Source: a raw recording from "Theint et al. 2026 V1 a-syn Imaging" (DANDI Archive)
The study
Lewy body dementias involve alpha-synuclein aggregates in cortical neurons and impaired visual perception. Thy1-jRGECO1a mice were injected in primary visual cortex (V1) with alpha-synuclein pre-formed fibrils, which seed aggregates, or a control solution, then imaged awake through a cranial window over the following months.

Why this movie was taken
It is one of many recordings in the collection, not chosen for what it shows, and may be uneventful. Mouse 649, awake and head-fixed, 3 months after injection; the file does not say which injection. Two-photon imaging of upper-layer V1; jRGECO1a brightens in neurons and their processes when they fire and does not report aggregates. Left: fluorescence, fixed contrast. Right: same field, dF/F against each pixel's 30th percentile in this clip, black 0% to white +110%; faint flickering grain is photon noise. By protocol, gratings drifting in one of 8 directions were shown to the opposite eye for 1 s, with 3 s gray between; onsets and directions are not in the file. Excerpt of 59.6 s, 150 frames, 0.4 s apart, each averaging 4 raw frames (10 Hz); rigidly aligned, smoothed; motion in depth remains. Pixels 1.1 µm.

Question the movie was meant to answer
How does cortical alpha-synuclein pathology affect visually evoked neuronal activity in V1? This clip alone cannot compare treatments.

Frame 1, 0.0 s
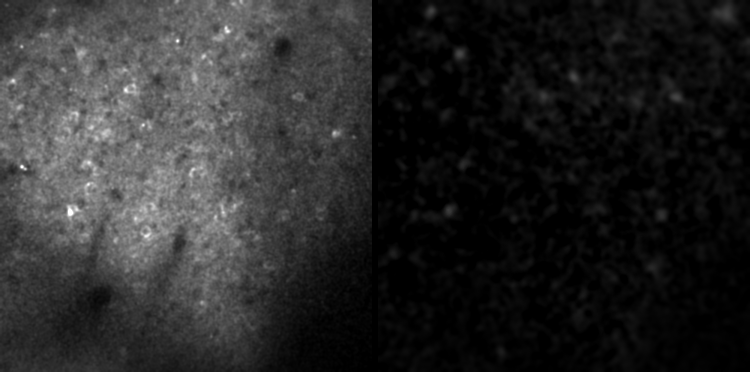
Upper-layer V1 is close to quiet as the clip opens, with only a few scattered neurons slightly above their own baselines. Thy1 drives jRGECO1a mainly in excitatory pyramidal cells. When such a cell spikes, calcium enters through voltage-gated channels, binds the sensor and brightens it, and the signal then decays over several hundred milliseconds, so brief bursts should span only one or a few frames here.

Several somata appear as rings because the sensor fills the cytoplasm and is largely excluded from the nucleus. The haze between them is neuropil, the mesh of dendrites and axons, and the unlabelled round and elongated gaps are probably blood vessels or their shadows. A few compact, very bright spots could be calcium-loaded cells or sensor accumulated in lysosomes, as described for jRGECO1a elsewhere; they cannot be read as aggregates.

In mouse V1, neurons respond selectively to grating direction, so each stimulus should recruit a sparse, intermingled subset, with recurrent excitation and inhibition shaping its size. The experiment asks whether synuclein pathology alters that recruitment. At this moment dF/F is faint, in soma-sized spots with no concerted rise in neuropil, which fits sparse spontaneous firing or a fading response; without stimulus times, I cannot tell which.

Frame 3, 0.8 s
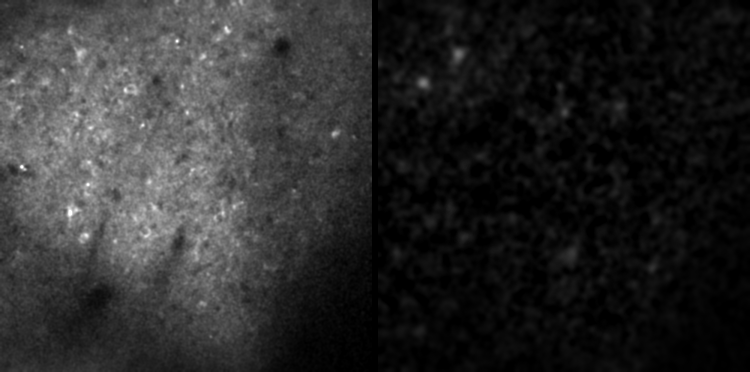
The V1 population stays sparsely active, with no coordinated rise across somata or neuropil that would suggest a strong response to a grating. Two neighbouring soma-sized spots stand out modestly by 0.8 s, about 40% above baseline. One was faintly raised at 0.0 s, dipped at 0.4 s, then returned; the other climbs step by step. Brief firing produces this by letting calcium into the cell body.

Elsewhere, a few faint ring-shaped somata dim while others become visible. jRGECO1a is dim in a resting cell, so an outline can come and go with that cell's own calcium. The other resting outlines and the vessel-like gaps keep their contrast and place, so the imaged plane has probably not moved much, and unrelated cells firing one at a time explains the exchange better. A small movement of the awake mouse's brain in depth cannot be ruled out for the faintest cells. Such scattered, unshared firing is what spontaneous activity between stimuli would look like.

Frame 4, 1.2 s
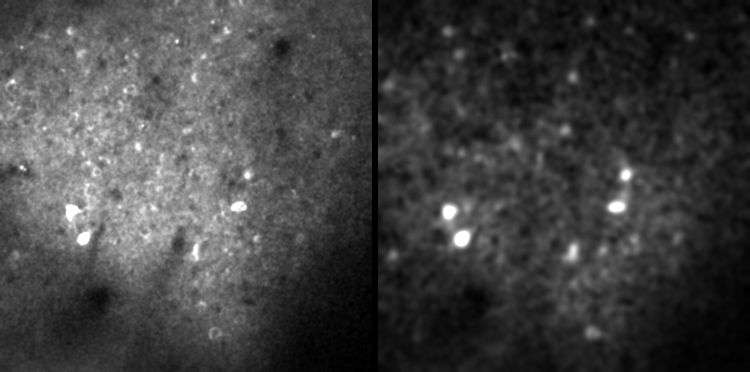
A small ensemble of V1 neurons has now fired almost together, the first clear population event of the clip. Two neighbouring somata that were already visible at 0.8 s jump to the top of the dF/F range within one 0.4 s step. A second close pair also brightens to near the top, and a fifth, elongated profile rises a little less. Faint streaks by the second pair are probably calcium in proximal dendrites.

The neuropil between them jumps from about 4% to 23% across the field, far more in absolute terms than the vessel shadows, so it reports many labelled dendrites and axons active at once. Sparse strong cells over a shared neuropil rise is what a grating would be expected to evoke; in mouse V1, neuropil follows drifting gratings more reliably than single somata do [PMC5519560]. A spontaneous or arousal-linked burst could look the same.

The two spots from 0.8 s no longer stand out clearly from the raised background. Other faint rings become visible, while most resting outlines stay put, so weaker cells joining the response is likelier than a change of focus.

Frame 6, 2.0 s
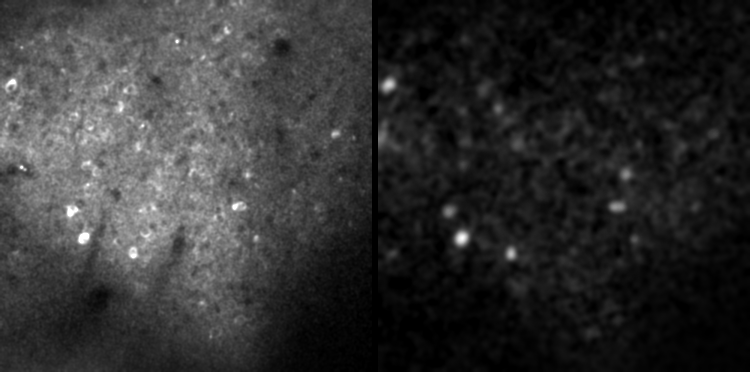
The ensemble's burst is ending, with calcium falling at different rates from cell to cell. All four strong somata stay near the top of the dF/F range through 1.6 s, then three drop to about half by 2.0 s, while one of the first pair remains bright. The neuropil rise, barely eased at 1.6 s, falls to under half its peak by 2.0 s, so the shared input is fading but has not fully gone. In Thy1-jRGECO1a mice the sensor's response to gratings halves in under 0.2 s after the last peak [PMC6181368], so the cell that stays bright probably kept firing or took in a larger calcium load. A rise lasting roughly 0.8 s would suit a 1 s grating, but does not prove one.

The elongated fifth profile is almost back to background by 1.6 s while the others hold, as a short burst in that cell would leave it. Two other somata peak only at 2.0 s, one at the tissue's edge and one near the first pair. Both climbed in place over the previous steps, so they are probably late-firing members of the response.

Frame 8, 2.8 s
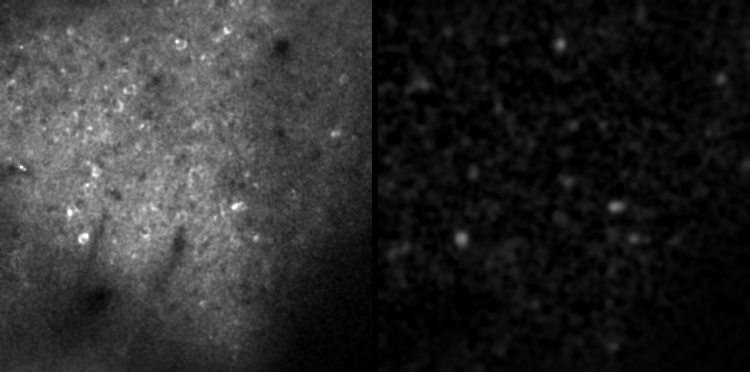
The ensemble keeps returning to rest, and its most persistent neuron now shows a graded decline. This brighter member of the first pair loses dF/F stepwise, to about 60% at 2.4 s and 45% at 2.8 s, while its partner is already weak by 2.4 s. The tail outlasts the sensor's own fast decay, so it probably reflects slow calcium extrusion after a strong burst, a few late spikes, or both. Neuropil is nearly back to baseline, so little shared input is left to drive it.

One member of the second pair does not simply decay: it brightens again at 2.4 s, from about 53% to 79%, then falls by 2.8 s, as its partner fades steadily. A brief second burst in that cell alone explains this best, since its neighbour at the same depth does not change with it.

The late soma near the first pair falls in two steps and the edge soma is almost lost by 2.8 s, as expected when short bursts end. The few faint rings that become visible elsewhere show only modest dF/F, so I see no new population response.

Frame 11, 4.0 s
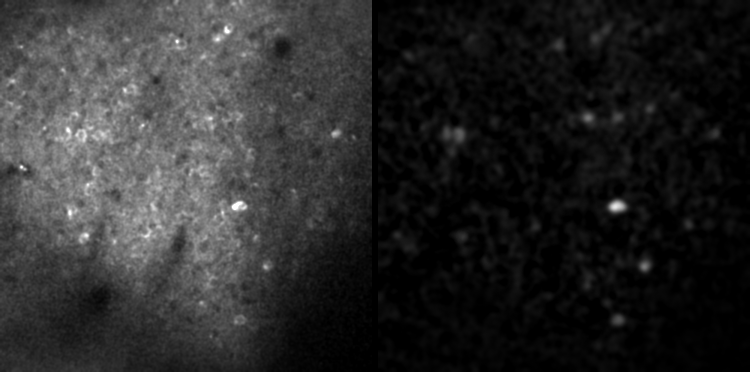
A second, smaller group of V1 neurons fires at 3.2 s. Two cells of the earlier ensemble still carrying residual signal at 2.8 s, the persistent left soma and the elongated right one, jump back to the top of the dF/F range in one step, in the same places: they have spiked again. A lower ring-shaped cell, hardly visible before, rises to about 77% with them and then fades gradually over the next frames, so it too probably fired.

The cells recover at different rates. The left soma halves by 3.6 s and is weak by 4.0 s, while the elongated one, perhaps two touching cells, holds its peak through 3.6 s and is only starting to decline, probably after more or longer firing. Neuropil rises weakly at 3.2 s and fades, suggesting less shared input than at 1.2 s.

These bursts begin about 2 s apart, but gratings should start every 4 s, so at least one is not an onset response. If the first was, this one falls roughly 1 s after that grating ended, and could be an offset response, recurrent re-firing or spontaneous activity. At 4.0 s an adjacent pair of rings higher on the left begins to brighten.

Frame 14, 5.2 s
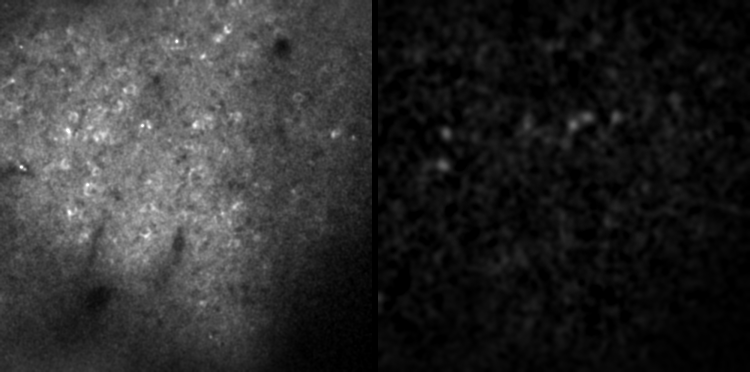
A third, loosely synchronous set of V1 neurons fires at 4.4 s while the previous burst is still clearing. The paired somata that were faintly raised at 4.0 s brighten in place to about 80% and 55%, so their firing began then. Other scattered somata rise moderately, but neuropil changes little, with only a weak, patchy lift through 4.8 s, suggesting limited shared input. This is a different set of cells from the one that dominated at 1.2 and 3.2 s.

One of the pair stays bright at 4.8 s while its partner drops to background level in one or two steps. The sensor is fast enough to allow that after a short burst, and the neighbours' outlines hold, so the two cells probably fired for different lengths of time. By 5.2 s the remaining cells are fading together. The elongated profile finishes its decline over about 1.5 s, slower than the sensor itself, consistent with slow extrusion or trailing spikes after strong firing.

If the 1.2 s burst followed a grating, the next response would be due around now. None is clear yet, which weakens that reading without excluding it, since another direction could recruit fewer cells and start a little later.

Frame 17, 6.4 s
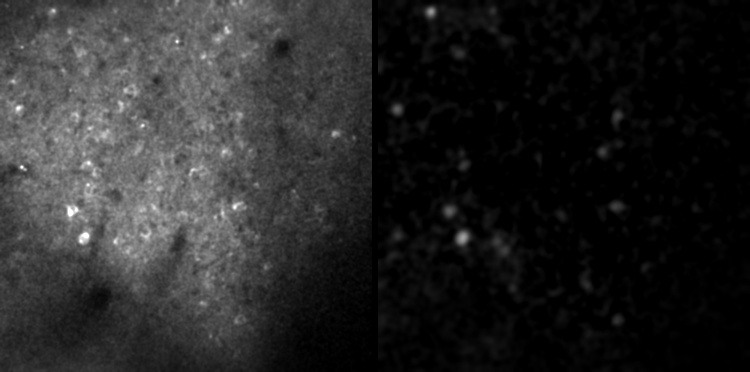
Two neurons of the first ensemble fire again at 6.0 s, after the third set has largely faded by 5.6 s. The dominant pair is the lower cell of the left pair and the elongated profile across the field, the same two that led at 1.2 and 3.2 s; the upper left cell rises more weakly. All brighten in place, which means renewed spiking.

The two cells recover differently: the elongated one has lost most of its signal by 6.4 s, while the left stays near its peak, probably because it fired longer. Neuropil is raised across the field at 5.6 to 6.0 s, to about 8%, then drops to zero at 6.4 s, so a shared input has begun and ended within about a second. Two somata near the upper-left edges stand out only at 6.4 s, as late brief firing would.

The neuropil rise starts about 4.4 s after the one at 1.2 s, close to the 4 s grating cycle given 0.4 s frames and a patchy start. Weaker than the first, it could be the next grating response with a different direction. A spontaneous burst remains possible from two events alone.

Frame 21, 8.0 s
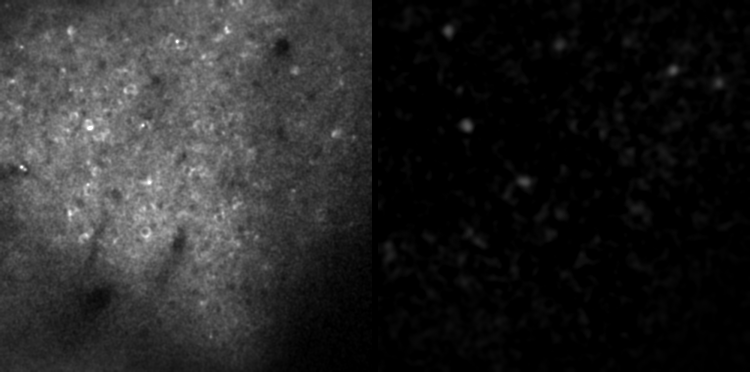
The V1 population falls back to near quiet after the shared rise at 6.0 s, and then a few neurons fire one by one rather than together. The lower left soma drops from about 54% to 12% between 6.4 and 6.8 s, although its ring outline remains, and its upper neighbour fades in the same step. Neuropil is already at baseline, so these cells are probably clearing calcium after their input stopped. The late edge cells fade too, so their activity was brief.

At 7.2 s, weak patchy neuropil and a few faint somata rise mainly toward the upper right, but this fades by 7.6 s. It falls 4 s after the 3.2 s burst, yet recruits no strong cells, so it is poor evidence for a grating response.

One soma near the upper left then brightens at 7.6 s, to about 43%, and is declining by 8.0 s, as two others farther down rise by 25 to 30%. Resting outlines stay constant and neuropil does not rise with them, so sparse spontaneous spiking is likelier than shared drive.

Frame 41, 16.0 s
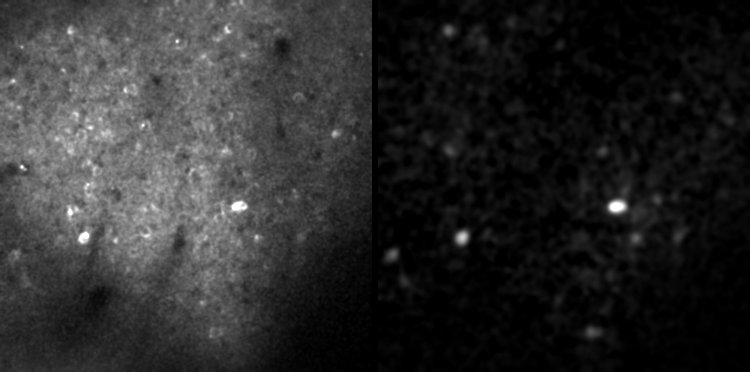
V1 gives two shared responses about 4 s apart, with near quiet between them, and two of the second one's neurons later fire again. Neuropil starts to rise at 9.2 s and peaks at 9.6 s, when the elongated right soma, the lower left soma, a soma above the left pair and one toward the upper right all brighten. The upper left soma is brightest at 10.4 s, as neuropil is ending, and one compact right-side soma fires at 10.8 s. By 11.6 to 12.8 s only a few weak somata stand out.

Neuropil begins rising again at 13.2 s. The upper left soma reaches the top of the dF/F range by 13.6 s, its lower neighbour follows from 14.0 s, and by 14.4 s that cell and the elongated soma peak with it as neuropil strengthens. Faint streaks near the left pair are probably active dendrites. The left pair is weak by 15.6 s, the elongated soma somewhat less so.

At 16.0 s the lower left and elongated somata rise again together, to about 70% and the top of the range, while the upper soma and neuropil stay low. Joint return of two distant cells suggests shared input or coupling. These onsets, 4.0 s apart and on the grid from 1.2 s, point to gratings; the 16.0 s burst falls off it.

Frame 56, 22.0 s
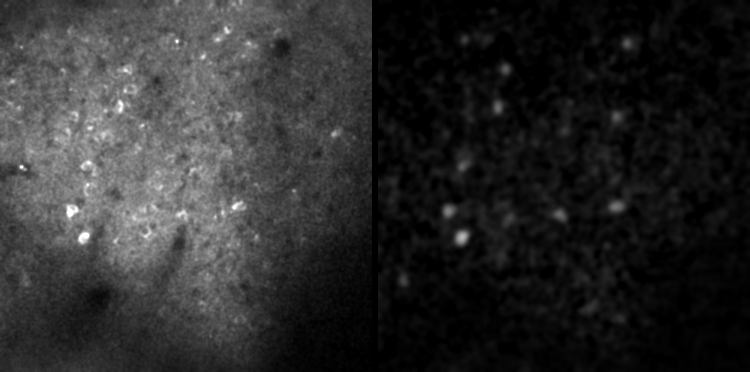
V1's shared drive keeps returning at roughly 4 s intervals, repeatedly recruiting overlapping neurons. Neuropil rises from 17.2 s, peaks at 17.6 s and is falling by 18.4 s, then rises again between 21.2 and 21.6 s. Together with the rises at 9.6 and 13.6 to 14.4 s, this spacing strengthens the case for grating responses.

The lower left soma and the distant elongated right soma are strong in both rises. The third soma above the left pair joins most strongly at 17.6 s, and the upper left soma at 21.6 s. A bottom soma peaks late, at 18.4 s, and is still bright at 18.8 s with the neuropil gone.

Between the rises, the lower left and elongated somata both dim at 18.8 s and both rebound by 19.2 to 19.6 s, while neuropil stays low, so they probably fire together outside the shared drive, as they did at 16.0 s. Both fall sharply by 20.0 s, leaving near quiet at 20.4 to 20.8 s, before firing again from 21.2 s.

If directions changed, these cells may be broadly tuned or unusually excitable. By 22.0 s the ensemble is fading, and a few weak new somata are probably firing late.

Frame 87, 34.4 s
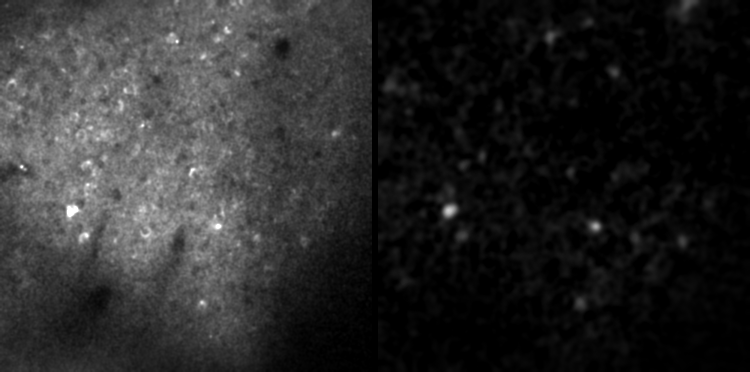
V1 gives three more shared responses on the 4 s rhythm, each with a different balance of cells. After one central soma fires on its own at 22.4 to 22.8 s, neuropil rises from 25.2 s and peaks at 25.6 s, with both cells of the left pair at the top of the dF/F range and the elongated right soma at about half of it. At 29.6 to 30.0 s neuropil rises almost as much, but only the third soma above the left pair responds clearly. Between these, at 27.6 to 28.8 s, and again at 31.6 to 32.8 s, the population is almost silent.

Neuropil climbs again from 33.2 s and peaks at 33.6 s, when the upper left soma is at the top of the range, the third soma is strong and several scattered cells join. The upper soma leads its lower neighbour, which is clearest at 34.0 s. The elongated soma does not respond at 29.6 or 33.6 s. A regular shared input with a changing active subset is what gratings of varying direction would give, although adaptation or arousal could also alter recruitment.

By 34.4 s neuropil has collapsed, while the upper soma declines more slowly, probably through calcium extrusion. Another compact soma brightens just then, as brief late firing would.

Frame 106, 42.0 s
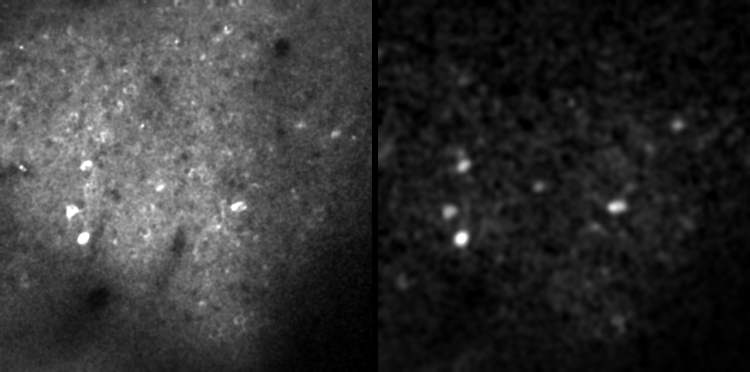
V1 is driven twice more, about 4 s apart, and the same core neurons carry both responses. Neuropil is raised from 37.6 s, and by 38.0 s the upper soma of the left pair is already near the top of the dF/F range. By 38.4 s the lower neighbour, the elongated right soma that had been silent since about 26 s, and a bottom soma peak with several weaker cells; a faint streak beside the left pair at 38.8 s is probably an active dendrite.

The upper soma is weak by 39.2 s while the lower left and elongated somata decline more slowly. From 40.0 to 40.8 s neuropil is quiet and a few upper-left somata, including the adjacent pair that fired at 4.4 s, become active on their own. At 41.6 s neuropil rises again with the left pair and a third soma above it; the elongated soma peaks by 42.0 s.

These rises fit the 4 s cycle from 33.6 s, supporting visual drive. The upper soma does not consistently lead: the lower is already brighter at 41.6 s. A central soma joins briefly each time, but it is a different cell at 38.4 s and at 42.0 s. Repeated core recruitment suggests broad tuning or high excitability if directions changed.

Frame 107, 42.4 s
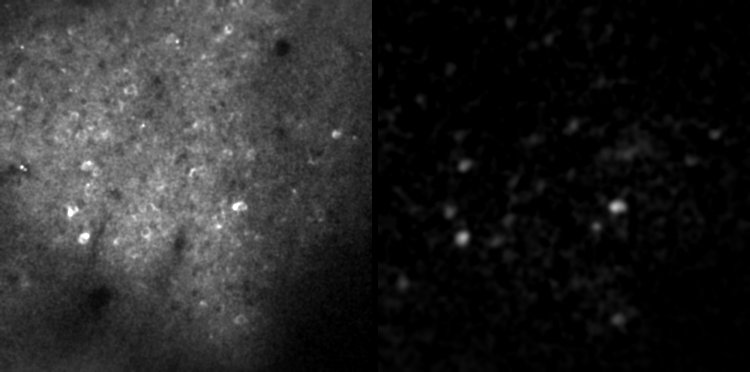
The shared drive to V1 has ended and the ensemble is now clearing calcium, with the neuropil dropping from about 10% to baseline in one step while the core somata fade more slowly. The rise, seen at 41.6 and 42.0 s, lasted about as long as a 1 s grating. The lower cell of the left pair falls from the top of the dF/F range to about half, its upper neighbour and the third soma above them dim by more than half, and the elongated right soma loses least, having peaked last. These tails probably reflect calcium extrusion and unbinding from the sensor after spiking slows, with a few late spikes possible in the slowest cells.

The central soma that joined at 42.0 s falls almost to background in the same step, as a very short burst would. A small soma beside the elongated one persists, so it stands out more clearly as the neuropil around it goes dark, and may be firing late. Resting outlines elsewhere keep their contrast, so the drop is the network falling quiet rather than a loss of focus.

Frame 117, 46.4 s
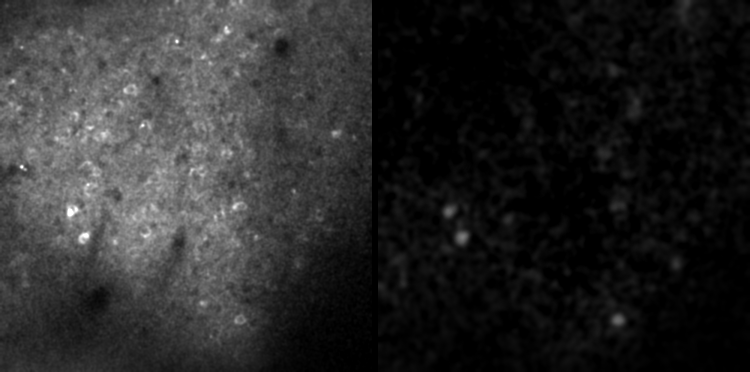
Between stimuli as inferred from the 4 s rhythm, V1 neurons fire individually or in small groups, and then a weak shared response arrives on schedule. The lower cell of the left pair, down to about 40% at 42.8 s, re-brightens to about 80% by 43.2 s and falls sharply by 43.6 s, just as a central soma flares. The elongated right soma does not decline steadily either: it drops to about 30% at 42.8 s and recovers to 45% by 43.2 to 43.6 s, and the bottom soma rises with it. The lower left and elongated cells thus fire together again with little neuropil rise, about 1.6 s after the shared onset, as they did at 16.0 and 19.6 s. Stimulus-offset firing or reactivation of a coupled ensemble could explain this. The network is almost silent by 44.4 s.

By 45.6 s a faint neuropil rise accompanies strong signal in the upper left-pair soma, about 4 s after the previous onset. This supports visual drive, but recruitment is sparse and the elongated soma does not rejoin; a less preferred direction could explain that. By 46.4 s neuropil has eased, the upper cell is dimming, and its lower neighbour and the bottom soma have brightened, probably firing late.

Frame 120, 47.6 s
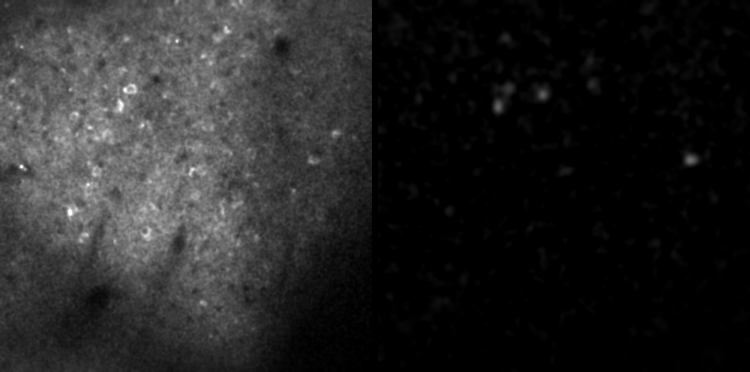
The weak response is over, and V1 is back in the inferred gray interval, where a few other neurons become active without shared drive. The lower cell of the left pair stays bright at 46.8 s, dims by 47.2 s and is at baseline by 47.6 s, a stepwise decline that suits calcium extrusion after firing. Its upper neighbour is already weak from 46.8 s. The bottom soma falls in two steps from 46.4 to 47.2 s, so it probably fired briefly and late, and its ring fades simply because a resting cell is dim.

A small cluster in the upper left is active by 47.2 s and holds at 47.6 s while the patchy neuropil darkens. One member's ring was already visible and the others brighten beside it, which favours modest local spiking. A right-side soma likewise brightens only at 47.6 s, and two cells near the left edge flash only at 46.8 s. Each is confined to about one 0.4 s frame, which this fast sensor allows for a few spikes, and other resting outlines do not change with them.

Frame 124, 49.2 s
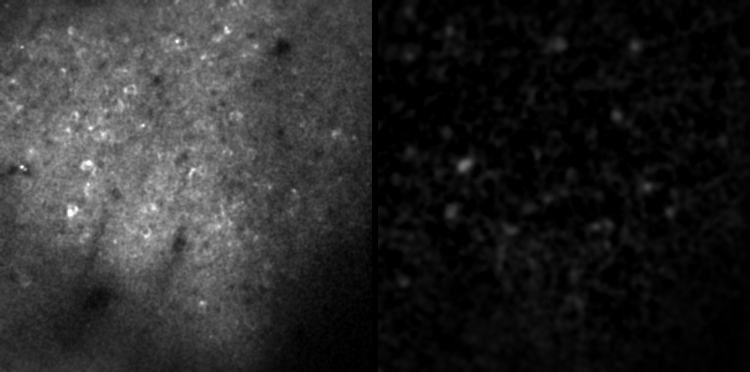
V1 stays in the inferred gray interval, with neurons firing one after another, and a faint shared rise appears only at the end. The upper soma of the left pair, near baseline at 47.6 s, rises by 48.0 s, peaks at about 40% at 48.4 s and then declines; its lower neighbour is raised only at 48.0 s. That gradual course in place suits a short run of spikes followed by calcium extrusion. As it dims, the third soma above it brightens at 48.8 s and strengthens at 49.2 s, so it is starting to fire. A soma at the upper left flares to about 53% at 48.0 s and then declines over the next second, alone.

The upper-left cluster has mostly faded by 48.0 s and the right-side soma from 47.6 s is back to background, so that cell's activity was brief.

Neuropil stays low through 48.8 s, then lifts weakly across much of the field at 49.2 s. The 4 s rhythm predicts a response near 49.6 s, so this could be its leading edge, but no strong ensemble has joined yet.

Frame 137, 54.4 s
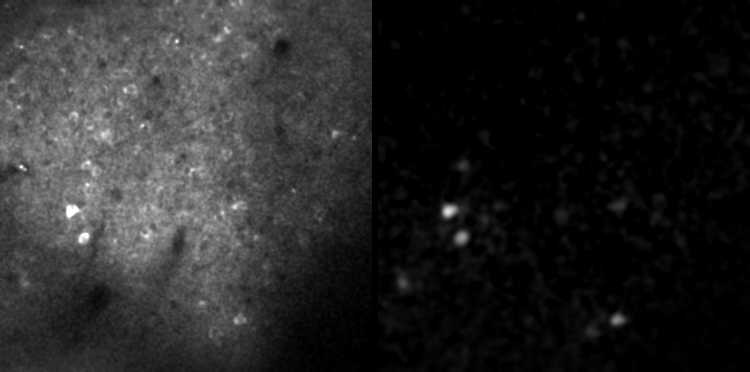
V1 gives two more shared responses about 4 s apart, separated by near silence, so the visual-drive reading gains support. The faint lift at 49.2 s does lead into a response: neuropil peaks at 49.6 s, about twice as strong in the lower tissue as in the upper, with the third soma above the left pair bright and the upper soma of the pair following at 50.0 s. A bottom soma fires at 50.4 s. By 50.8 s all of this has nearly gone, and at 52.0 to 52.8 s only isolated weak somata remain, which fits sparse spontaneous firing.

Neuropil then rises across the field at 53.6 s, with only modest somatic signal. By 54.4 s it has collapsed, yet the left pair has climbed to about 77% and 54%, and the bottom soma is bright. These neurons start firing strongly only about 0.8 s after the shared rise begins, near the expected end of a 1 s grating, perhaps through recurrent excitation or as an offset response. All brighten in place, the lower left cell from a ring that was simply faint at rest.

